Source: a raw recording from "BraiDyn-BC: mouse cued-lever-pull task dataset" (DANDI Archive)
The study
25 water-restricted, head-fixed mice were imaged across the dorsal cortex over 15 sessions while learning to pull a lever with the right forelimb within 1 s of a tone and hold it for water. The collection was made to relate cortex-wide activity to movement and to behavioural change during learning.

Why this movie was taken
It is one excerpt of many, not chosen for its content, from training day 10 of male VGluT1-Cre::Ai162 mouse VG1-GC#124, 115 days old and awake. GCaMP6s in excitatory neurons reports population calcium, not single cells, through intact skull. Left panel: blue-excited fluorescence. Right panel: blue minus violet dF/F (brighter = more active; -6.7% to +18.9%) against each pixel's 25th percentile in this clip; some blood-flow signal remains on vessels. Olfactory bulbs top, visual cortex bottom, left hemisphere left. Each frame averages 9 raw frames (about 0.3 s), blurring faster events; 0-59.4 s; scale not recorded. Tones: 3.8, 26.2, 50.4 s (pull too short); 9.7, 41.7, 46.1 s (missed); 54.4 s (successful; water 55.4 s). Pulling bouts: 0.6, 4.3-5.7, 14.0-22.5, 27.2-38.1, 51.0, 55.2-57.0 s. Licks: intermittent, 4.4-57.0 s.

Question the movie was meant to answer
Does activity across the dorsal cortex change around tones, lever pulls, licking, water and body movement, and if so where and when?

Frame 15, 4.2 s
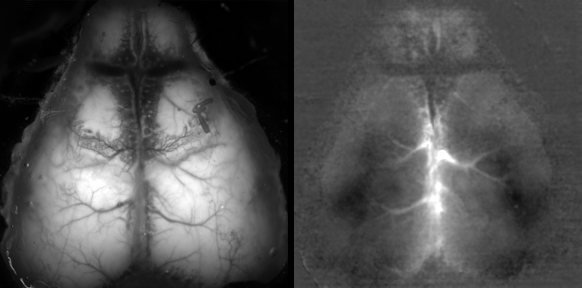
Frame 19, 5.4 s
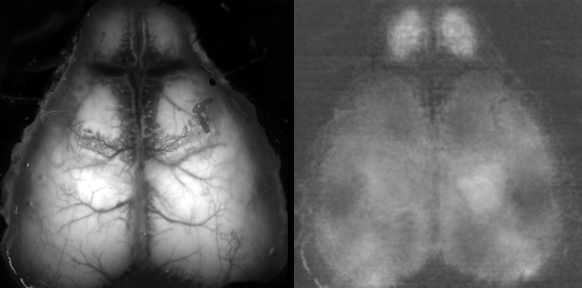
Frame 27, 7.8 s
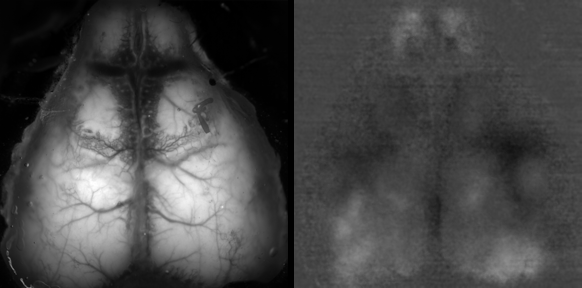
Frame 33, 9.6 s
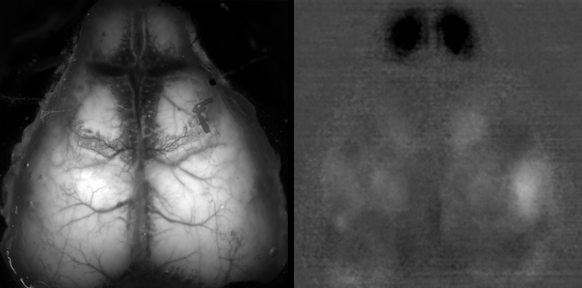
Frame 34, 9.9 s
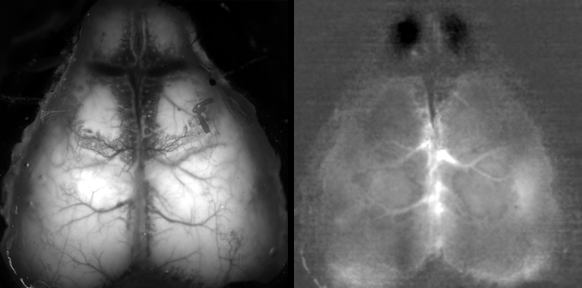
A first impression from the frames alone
The veins brighten in one step within a frame of most tones, including a missed one. Seen: the venous tree brightens abruptly at 4.2, 9.9, 26.4, 50.7 and 54.6 s, weakly at 42.0 s, and not after the 46.1 s tone. At 9.9 s there is neither pull nor lick. The veins also become less dark in the raw fluorescence. Established: vessels contain no GCaMP and blood absorbs the light, and large draining veins are reported to lose blood at locomotion onset (PMC11931294). Inference: the tone triggers a startle or bracing movement that raises pressure and empties the veins. If so, part of an apparent cortex-wide tone response in such data is vascular. Similar steps without a tone (13.5-14.4 s) suggest movement is the immediate cause.

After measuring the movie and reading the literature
Brain veins briefly pale after most tones
In this one-minute movie the large veins on top of a mouse's brain suddenly brighten within about half a second of five of seven sound cues, most simply because blood briefly leaves them, and whether the cue itself or the movement that usually follows it is the trigger remains unsettled.

First, what could not be tested: no frame-by-frame load, body video, full-rate violet trace, vein width, pressure or indicator-free mouse was available. The trigger and mechanism are therefore inferred.

What is seen is solid. In this mouse the sagittal sinus and the veins that join it brighten abruptly after 5 of 7 tones, weakly after a sixth, and not promptly after the 46.1 s tone. In raw blue light the sinus gains about 24-26 points at 4.2 and 9.9 s, so neither the subtraction nor the averaging created it. Residual shift is under 0.1 pixel, empty pixels are flat, profiles lift without sliding, and the estimated violet signal rises too. Vein contrast falls 7-14% in the sinus, hook and posterior veins; some surface speckle falls 2-3%, so a little defocus is possible. Loss of light-absorbing blood is the simplest reading.

The same veins brighten in 5 of 5 other movies, but tone-locking is not general: 13 of 36 tones give a rise above the clip's own 90th percentile, 12 of 30 with a lick or pull nearby and 1 of 6 without. In the same mouse on day 1, 3 of 3 unaccompanied tones left the veins almost unchanged. This favours movement as the usual trigger. The evidence is mixed, however. The one exception, 9.9 s, is a full-size step with no lick or pull. Vessel brightness follows load, but after subtraction of flanking cortex the correlation vanishes in 3 of 6 movies, and only 4 of 46 movement onsets away from tones give a top-5% step. I put movement as usual trigger at 65%.

Pressure emptying the veins is plausible. Eyre and colleagues saw an early haemoglobin fall in the same veins at locomotion onset, independent of its size, and discussed pressure (PMC11931294). Pressure rises before locomotion and with twitches (PMC8802326). What remains new is the setting: a cued forelimb task and calcium-imaging data.

The practical consequence is modest. On vessels blue steps are about twice violet, so the 1:1 display leaves a vascular remainder near the midline; doubling the violet term roughly halves the step there but leaves a residue in much of cortex. The authors fit a slope instead, so their processed traces need not share this error. The passages read in their paper do not describe the pattern.

Verdict: observation confirmed in this excerpt; explanation partly supported; a new setting of a known effect.

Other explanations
1. The tone itself (reflex, arousal or learned preparation) without movement, or tone and movement together (about 20%). For: 9.9 s; only 4 of 46 non-tone movement onsets reach the top 5% against 6 of 36 tones. Against: 3 of 3 unaccompanied day-1 tones give 0.5-1.4%; 5 of 6 unaccompanied tones overall stay below the 90th percentile; 46.1 s shows nothing early. One of these six (41.7 s) has licking before and during the tone.
2. Lateral or axial displacement, or defocus (about 5%). For: speckle loses 2-3% contrast, pigment mark 1.8% at 50.7 s. Against: shift mostly <=0.03 px, no bipolar edges, vein contrast falls far more. Axial motion with real compression cannot be separated from compression.
3. Neuronal light scattered over the veins (about 5% as sole cause; likely contributor). For: flank brightens too, and added light also lowers contrast. Against: step largest on vessels, violet rises.
4. Fast venous deoxygenation (about 3%). For: blue rises more than violet. Against: too fast along the whole sinus (inference).
5. Lamp or camera change (<1%): empty pixels flat.

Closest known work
Nearest, opened: PMC11931294 (Eyre et al. 2025). In awake head-fixed mice total haemoglobin falls early in veins draining to the sagittal sinus at locomotion onset, independent of locomotion size; pressure compression is discussed, not measured. Same vessels, sign, early timing. Different: reflectance, running, no tone, no neural measure. What is left as new: the same kind of step after tones in a forelimb task, in calcium-imaging data, once (9.9 s) without logged lick or pull.
PMC8802326 (opened): pressure rises before locomotion and with twitches; no sinus imaging in passages read.
PMC4181491 (opened; abstract): most dural vessels constrict during running, pial vessels dilate.
PMC6893036 (word search only): no match for sinus or draining vein.
PMC9191662 (word search): no passage on vein constriction.
PMC12307678: source paper; not reported in passages read. Gao and Drew's full paper is known only through PMC11931294; searches ran out.

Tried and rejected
A general tone response: single-frame steps above the clip's 95th percentile after only 6 of 36 tones; missed tones median percentile 0.61, too-short 0.91, successful 0.84.
A general movement response: 4 of 46 non-tone onsets, median percentile 0.70. Many are mid-bout, and the window is only three frames.
Accompanied versus unaccompanied tones: vessel rise median 18.3% (n=30) against 4.5% (n=6), p=0.03; minus flank 11.2 against 1.7, p=0.02. It pools trials within 4 mice, so it is only indicative, and the unaccompanied group comes from one mouse.
Limits of the data: 9-frame averaging cannot order tone, movement and vein within 0.3 s, and may merge or hide a faster event; load is a 2-s mean; violet is inferred from an 8-bit display with dim pixels damped; vessel pixels were chosen by variability in the same clips, blind to tones; each clip is one minute of a session. Baseline choice only rescales steps. Averaging or excerpting cannot create a vessel-shaped step in raw blue, but the tone-locking could be particular to this excerpt.

